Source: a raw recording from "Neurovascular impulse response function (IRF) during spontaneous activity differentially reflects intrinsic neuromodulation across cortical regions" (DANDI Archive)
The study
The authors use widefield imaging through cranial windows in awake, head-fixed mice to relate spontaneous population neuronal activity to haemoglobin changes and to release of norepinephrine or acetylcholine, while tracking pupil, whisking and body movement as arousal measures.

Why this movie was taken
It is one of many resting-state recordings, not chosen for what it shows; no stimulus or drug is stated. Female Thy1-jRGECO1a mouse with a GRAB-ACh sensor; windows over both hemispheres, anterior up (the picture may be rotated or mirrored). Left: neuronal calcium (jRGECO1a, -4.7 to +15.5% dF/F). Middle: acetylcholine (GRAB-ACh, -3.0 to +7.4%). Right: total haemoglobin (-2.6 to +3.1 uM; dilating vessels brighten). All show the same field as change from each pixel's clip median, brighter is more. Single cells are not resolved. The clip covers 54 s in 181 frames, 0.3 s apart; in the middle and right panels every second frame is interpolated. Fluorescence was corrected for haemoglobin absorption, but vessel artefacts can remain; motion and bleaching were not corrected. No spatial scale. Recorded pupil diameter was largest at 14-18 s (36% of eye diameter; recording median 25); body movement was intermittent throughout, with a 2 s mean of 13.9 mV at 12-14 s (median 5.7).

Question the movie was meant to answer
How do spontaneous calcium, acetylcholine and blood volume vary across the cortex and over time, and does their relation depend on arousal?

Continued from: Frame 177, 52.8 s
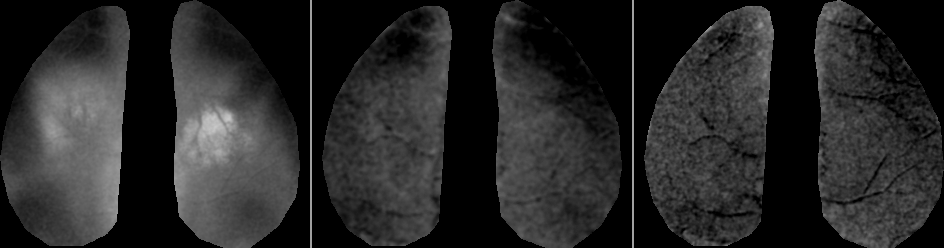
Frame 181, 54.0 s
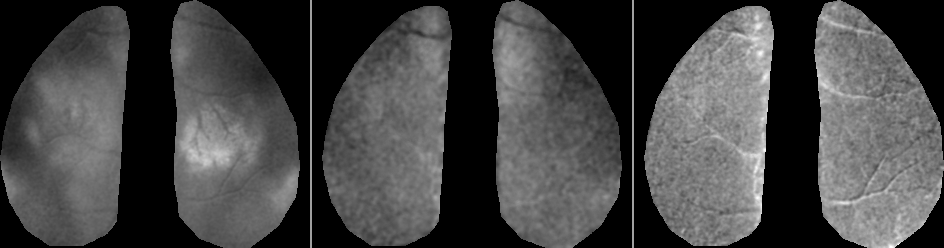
Limb sensorimotor neurons on both sides stop firing, then burst again, probably with two movements separated by a brief pause. Calcium returns to about its median across cortex by 53.1 s, with faint anterolateral and posterolateral activity, then drops much further at 53.7 s, lowest laterally and in the dominant patch's core. This cortex-wide pause gives way within 0.3 s: by 54.0 s both limb areas fire, the dominant one most strongly at its posterior border, with posterolateral foci on both sides.

Acetylcholine is still low at 53.4 s, 0.6 s after the previous limb burst, so that burst did not recruit a prompt cholinergic rise. It then rises broadly by 54.0 s in both hemispheres, slightly more in anteromedial frontal cortex. This fits a delayed cholinergic burst or release with the new movement; interpolation hides whether it leads the limb burst.

Blood volume rebounds largely within 0.6 s, with parasagittal vessels brightening, favouring venous refilling or displacement; dilation may add. Frontal vessels stay dark for acetylcholine as they refill, suggesting local undercorrection, which cannot explain the tissue's acetylcholine rise.

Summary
Pyramidal neurons, basal forebrain cholinergic axons and cortical vessels vary on different scales in this awake mouse. Limb sensorimotor neurons fire in sharply bordered patches, usually on both sides and stronger in one, at 2.7, 5.7, 7.8, 9.3, 11.7-15.9, 18.9, 23.7, 25.2, 27.6, 29.1, 31.2, 36.9, 38.4, 40.8, 47.4, 48.6, 50.4, 52.8 and 54.0 s. The strongest spell overlaps recorded movement at 12-16 s. Lateral, probably barrel or face, neurons fire less symmetrically: sometimes in near-mirror patterns (33.3, 47.1 s), often on one side (27.3, 29.1, 42.6, 46.8 s).

Acetylcholine changes more broadly, often peaking in anteromedial frontal cortex (13.2, 25.2, 38.4, 47.4 s). Release probably comes in bursts and clears over about a second or more.

Total haemoglobin rises along branching vessels at 13.2-15.3 s, plausibly as arterioles dilate after the burst. Abrupt drops at 12.0, 25.2, 36.6, 50.4 and 52.8 s recover within about 0.6-1.2 s, most of them deepest along vessels converging on the midline. They look more like venous emptying, with some brain displacement, than constriction.

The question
The movie answers this partly. Calcium is focal and fast, acetylcholine is broad with a frontal bias, and blood volume is mostly diffuse or vessel-shaped. A weaker focal blood-volume signal also exists: the limb patches gain blood relative to their surroundings, by about 0.5 uM at 14.4-16.2 s, and this contrast follows calcium contrast best after about 1.2 s (correlation 0.67, falling to 0.4-0.5 once the large episode is left out).

Limb firing often accompanies acetylcholine release (13.2, 25.2, 47.4 s), but release also rises at rest (34.8 s), and firing occurs with frontal acetylcholine low (52.8 s).

Both limb firing and frontal acetylcholine are higher in the 2 s periods with more body movement (rank correlations about 0.56 and 0.63, 27 periods), so movement-related arousal matters. Pupil dependence remains unresolved. Acetylcholine falls through most of the largest-pupil period (14-18 s), consistent with a pupil that lags cholinergic activity (PMC5105162), but one large episode cannot establish it. Whether coupling itself changes with arousal cannot be decided from one 54 s clip. Haemoglobin and movement artefacts also intrude, acetylcholine and blood volume are sampled only every 0.6 s, and norepinephrine is absent here.

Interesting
1. One limb area usually fires more strongly than its partner; 5.7 s, when the partner leads, and 40.8 s, when they match, are exceptions. Another recording of this mouse shows the same bias, while two other mice do not, so it belongs to this animal or its preparation. It could reflect a preferred limb or posture, or uneven indicator expression or window quality. Limb tracking and matched stimulation of both paws would test it.

2. Frontal acetylcholine rises to about 7% at 13.2 s while frontal calcium rises only about 4%, far below the limb patches. Frontally projecting cholinergic neurons may be recruited preferentially, but the same mouse shows the frontal bias in another recording and a second mouse does not, so sensor expression may explain it. The limb patches also gain about 1% acetylcholine over their surroundings at 13.8-15.6 s. A similar local excess appears with a norepinephrine sensor in another mouse, so crosstalk or haemoglobin correction is as likely as local release. Imaging cholinergic axon calcium and a ligand-insensitive sensor would test both.

3. Midline vessels darken abruptly at 36.6 s, as limb calcium only begins to rise, and refill mostly within 0.6 s. Muscle tensing may raise intracranial pressure and empty veins. I am confident of the change, and of its recurrence with limb bursts at 12.0, 25.2 and 50.4 s, but venous emptying is only a hypothesis. Two-photon vessel diameters with displacement tracking, abdominal EMG and intracranial pressure would separate emptying from movement.

